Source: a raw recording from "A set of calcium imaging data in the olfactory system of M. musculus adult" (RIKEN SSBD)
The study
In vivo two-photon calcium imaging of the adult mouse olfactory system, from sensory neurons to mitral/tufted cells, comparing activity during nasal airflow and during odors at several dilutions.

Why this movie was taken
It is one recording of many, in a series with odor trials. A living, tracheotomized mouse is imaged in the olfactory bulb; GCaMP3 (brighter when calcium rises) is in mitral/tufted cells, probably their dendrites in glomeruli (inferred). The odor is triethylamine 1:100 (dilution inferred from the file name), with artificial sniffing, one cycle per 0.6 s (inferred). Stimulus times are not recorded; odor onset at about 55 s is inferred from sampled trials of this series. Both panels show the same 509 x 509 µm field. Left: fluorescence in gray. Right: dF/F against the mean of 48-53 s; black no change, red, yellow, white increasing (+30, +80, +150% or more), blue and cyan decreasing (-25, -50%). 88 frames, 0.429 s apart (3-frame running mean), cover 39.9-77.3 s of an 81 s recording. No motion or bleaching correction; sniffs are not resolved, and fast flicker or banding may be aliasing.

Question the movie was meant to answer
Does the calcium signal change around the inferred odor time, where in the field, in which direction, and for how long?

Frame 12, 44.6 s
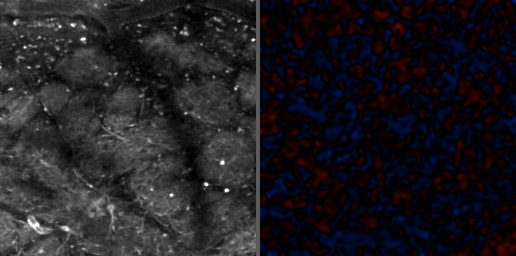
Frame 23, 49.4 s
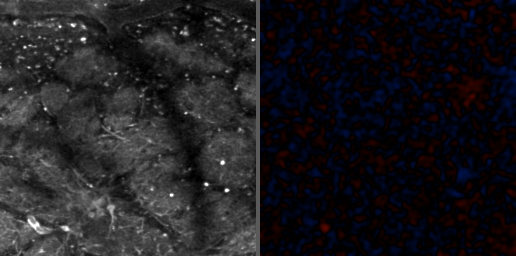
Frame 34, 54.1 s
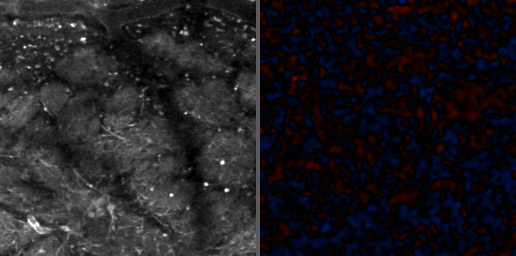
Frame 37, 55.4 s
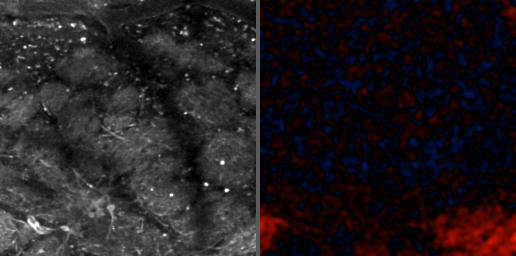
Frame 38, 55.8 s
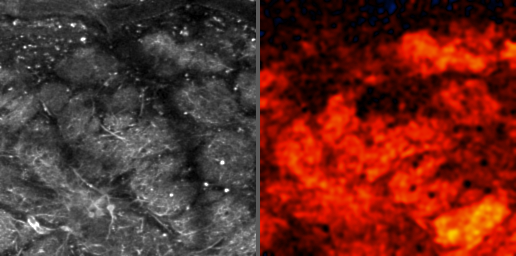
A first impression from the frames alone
One cell body is silenced while its neighbouring tufts are excited, then peaks about 4 s after their late gain, when they have nearly faded. Seen: the body falls below reference from about 57.5 s and stays near -20% while the adjacent strip is raised. It returns to reference near 68.7 s, passes above it at about 69 s, peaks near 58% at 72.5 s as the strip fades, and is back at rest by 75.2 s. Raised surrounding neuropil would add positive signal, so the true decrease may be larger. The strip's excess also narrows toward the body by 68.3-68.7 s. Before the odor, a weak rise over the strip at 41.6 s comes just before the body's burst at about 42 s, so the two may sometimes be coupled positively. Inference: the body may be inhibited by interneurons driven by the strip and then rebound, or be excited with delay by the strip's offset gain. It could also belong to another glomerulus that is itself suppressed. The several-second delay is long for simple post-inhibitory rebound.

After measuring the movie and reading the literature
One bulb neuron dims during odor, then rebounds
In one mouse's olfactory bulb, a single flickering nerve cell dimmed and flickered less while an odor excited the tissue around it, then rose above its earlier level when the odor apparently ended, in all three recordings opened of the same field.

Tests that would settle the cause could not be run: there are no spikes, blockers, z-stack, varied odor duration or blank trial. What follows concerns one cell in one field, seen in three trials with one odor.

Most of the field brightens with triethylamine. One bright body dims instead. In this movie its dF/F averages -15% at 61-66 s while the adjacent strip is raised, and it overshoots to +49% at 72.6 s. Trials 4 and 5 give -21 and -28%, then +40 and +34%. Over equal time windows its flicker during odor is smaller than in any pre-odor window in 3 of 3 trials, though in trial 5 the reduction is modest. I therefore say its activity falls, and do not claim that it stops firing. Among 35 to 52 bright spots per movie, it is the most suppressed each time.

Several measurements limit this. In 2 of 3 trials a brief rise precedes the fall. A larger region of interest dilutes the dimming, even reversing it in this movie. The field shifts by up to half a pixel around or before offset; registration preserves the suppression but lowers the gray overshoot in trials 4 and 5, where the gray signal is also clipped. Focus drift could contribute to overshoot size.

The first reader's four-second lag occurs in 1 of 3 trials. In the others the body is at reference by 67.8 s and near maximum by 69.6 s. Coupling with the strip before odor is inconsistent. Delayed excitation by the strip is unlikely.

Inhibition by the strip is untested and now seems less likely. A line of pixels runs from near the body away from the strip. Baseline correlation supports it in 2 of 3 trials. In time windows not used to draw it, its middle and far segments rise after odor in 3 of 3 and follow the body, r 0.59 to 0.90. This suggests a process of the same cell, but its end was not found and it may be a lateral dendrite. Lost excitatory drive, as PMC8059884 finds for suppressed glomeruli, remains a full rival to inhibition.

The event is known. PMC3578271 recorded juxtaglomerular cells that were active at rest, suppressed by odor, quick to resume, and rebounding in 4 of 7 with variable size. What remains is a further example with another indicator and odor. A raised state lasting to the end of the file is clear in only 1 of 3 trials. The source paper was not found, so whether the authors plotted this cell is unknown.

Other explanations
1. Lower drive or inhibition through another glomerulus. For: a line of pixels correlated with the body runs right, away from the strip, to about x=140-180. Baseline path r 0.35, 0.44, 0.12 (null maxima 0.20, 0.18, 0.17: 2 of 3 pass; the path was drawn on the pooled map, so partly circular). A new test in time windows not used to draw it: line minus flanks was above baseline at 69-72 s in the middle and far segments in 3 of 3 trials and followed the body (r 0.59-0.90), and the near segment rose in 2 of 3, with this movie's change (+0.003) within noise. The middle segment fell during odor in 3 of 3, but rising flanks could cause that. Against: the far segment did not clearly fall, no suppressed tuft was found, and it could be a lateral dendrite. PMC8059884: suppressed mitral/tufted calcium nearly always came with reduced glutamate. About 45%; compatible with the main account.
2. Delayed excitation by the strip's late gain. Against: lag 4.3 s once, about 1.3-2 s otherwise, and no stable baseline coupling. About 8%.
3. Motion or focus. For: a shift around offset, and a lower structure match during odor and after (0.98 before, 0.88-0.92 during), though the odor itself changes structure. Against: the suppression survives registration, other spots do not share it, and the line shares the rebound. About 4%; in-plane correction cannot exclude z drift as part of overshoot size.
4. State change unrelated to odor. Against: recovery within 1 s across 3 trials. No blank trial. About 4%.
5. Flicker as aliased sniffing. Peak intervals 2.2-3.9 s (one 9.5 s), while a 0.6 s cycle at 0.429 s aliases to about 1.5 s (inference). Unlikely, not excluded.

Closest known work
Nearest, opened: PMC3578271, in vivo calcium imaging with cell-attached recording of mouse juxtaglomerular neurons. Same: cells active at rest lose calcium slowly in odor and often return quickly at its end; 7 of 7 recorded inhibited cells were continuously active, median firing loss 88%, 4 of 7 fired above prestimulus rate after offset, with variable size; 12% of responding cells were INHIBITED. Differs: synthetic dyes, other odorants, typically 2 s pulses. Left as new: only a GCaMP3 example with triethylamine and a roughly 12 s inferred odor, and a raised state of seconds.
PMC8059884, opened (passages): suppressed mitral/tufted calcium tracks reduced glutamate in the same glomerulus; no overshoot passage seen.
PMC6397952, opened (passages): some mitral/tufted cells signal concentration decrements, like OFF cells; spikes per sniff.
PMC3610170, opened (passages): sniff bursts can mimic offset responses in awake mice; less applicable if sniffing was artificial.
PMC4219419, opened: no match for rebound, offset, inhibited or suppress.
PMC6620393 (abstract only): vasopressin tufted cells mainly inhibited by nerve stimulation in slices.

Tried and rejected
- Motion or focus as full explanation: rejected for the suppression; overshoot size in trials 4 and 5 partly sensitive to registration and clipping.
- Other dimming spots as further cases: upper-field spots dim by up to 29% in trial 4 but stay dim afterwards, so the count stays at one cell.
- Body-strip coupling before odor: inconsistent.
- A fixed 2.6 s rhythm: spectral peaks at 5.8, 2.6 and 4.8 s.
- Rebound size from the gray panel: saturates, up to 58-66% of ROI pixels.
- Tracing to a glomerulus: process-like line found, endpoint not found.
- Elevation of at least 9 s in two trials, as I first read it: narrowed to one clear trial of three.
- Flicker comparison with unequal windows: replaced by equal windows.
Processing: the 3-frame mean smooths flicker equally before and during odor and moves timing by about 0.4 s at most; it cannot invert the sign. Baseline subtraction could give negative dF/F if 48-53 s were unusually bright, but the body is above its odor level throughout the 15 s before odor. The excerpt ends at 77.3 s, which truncates the trial 4 rebound.

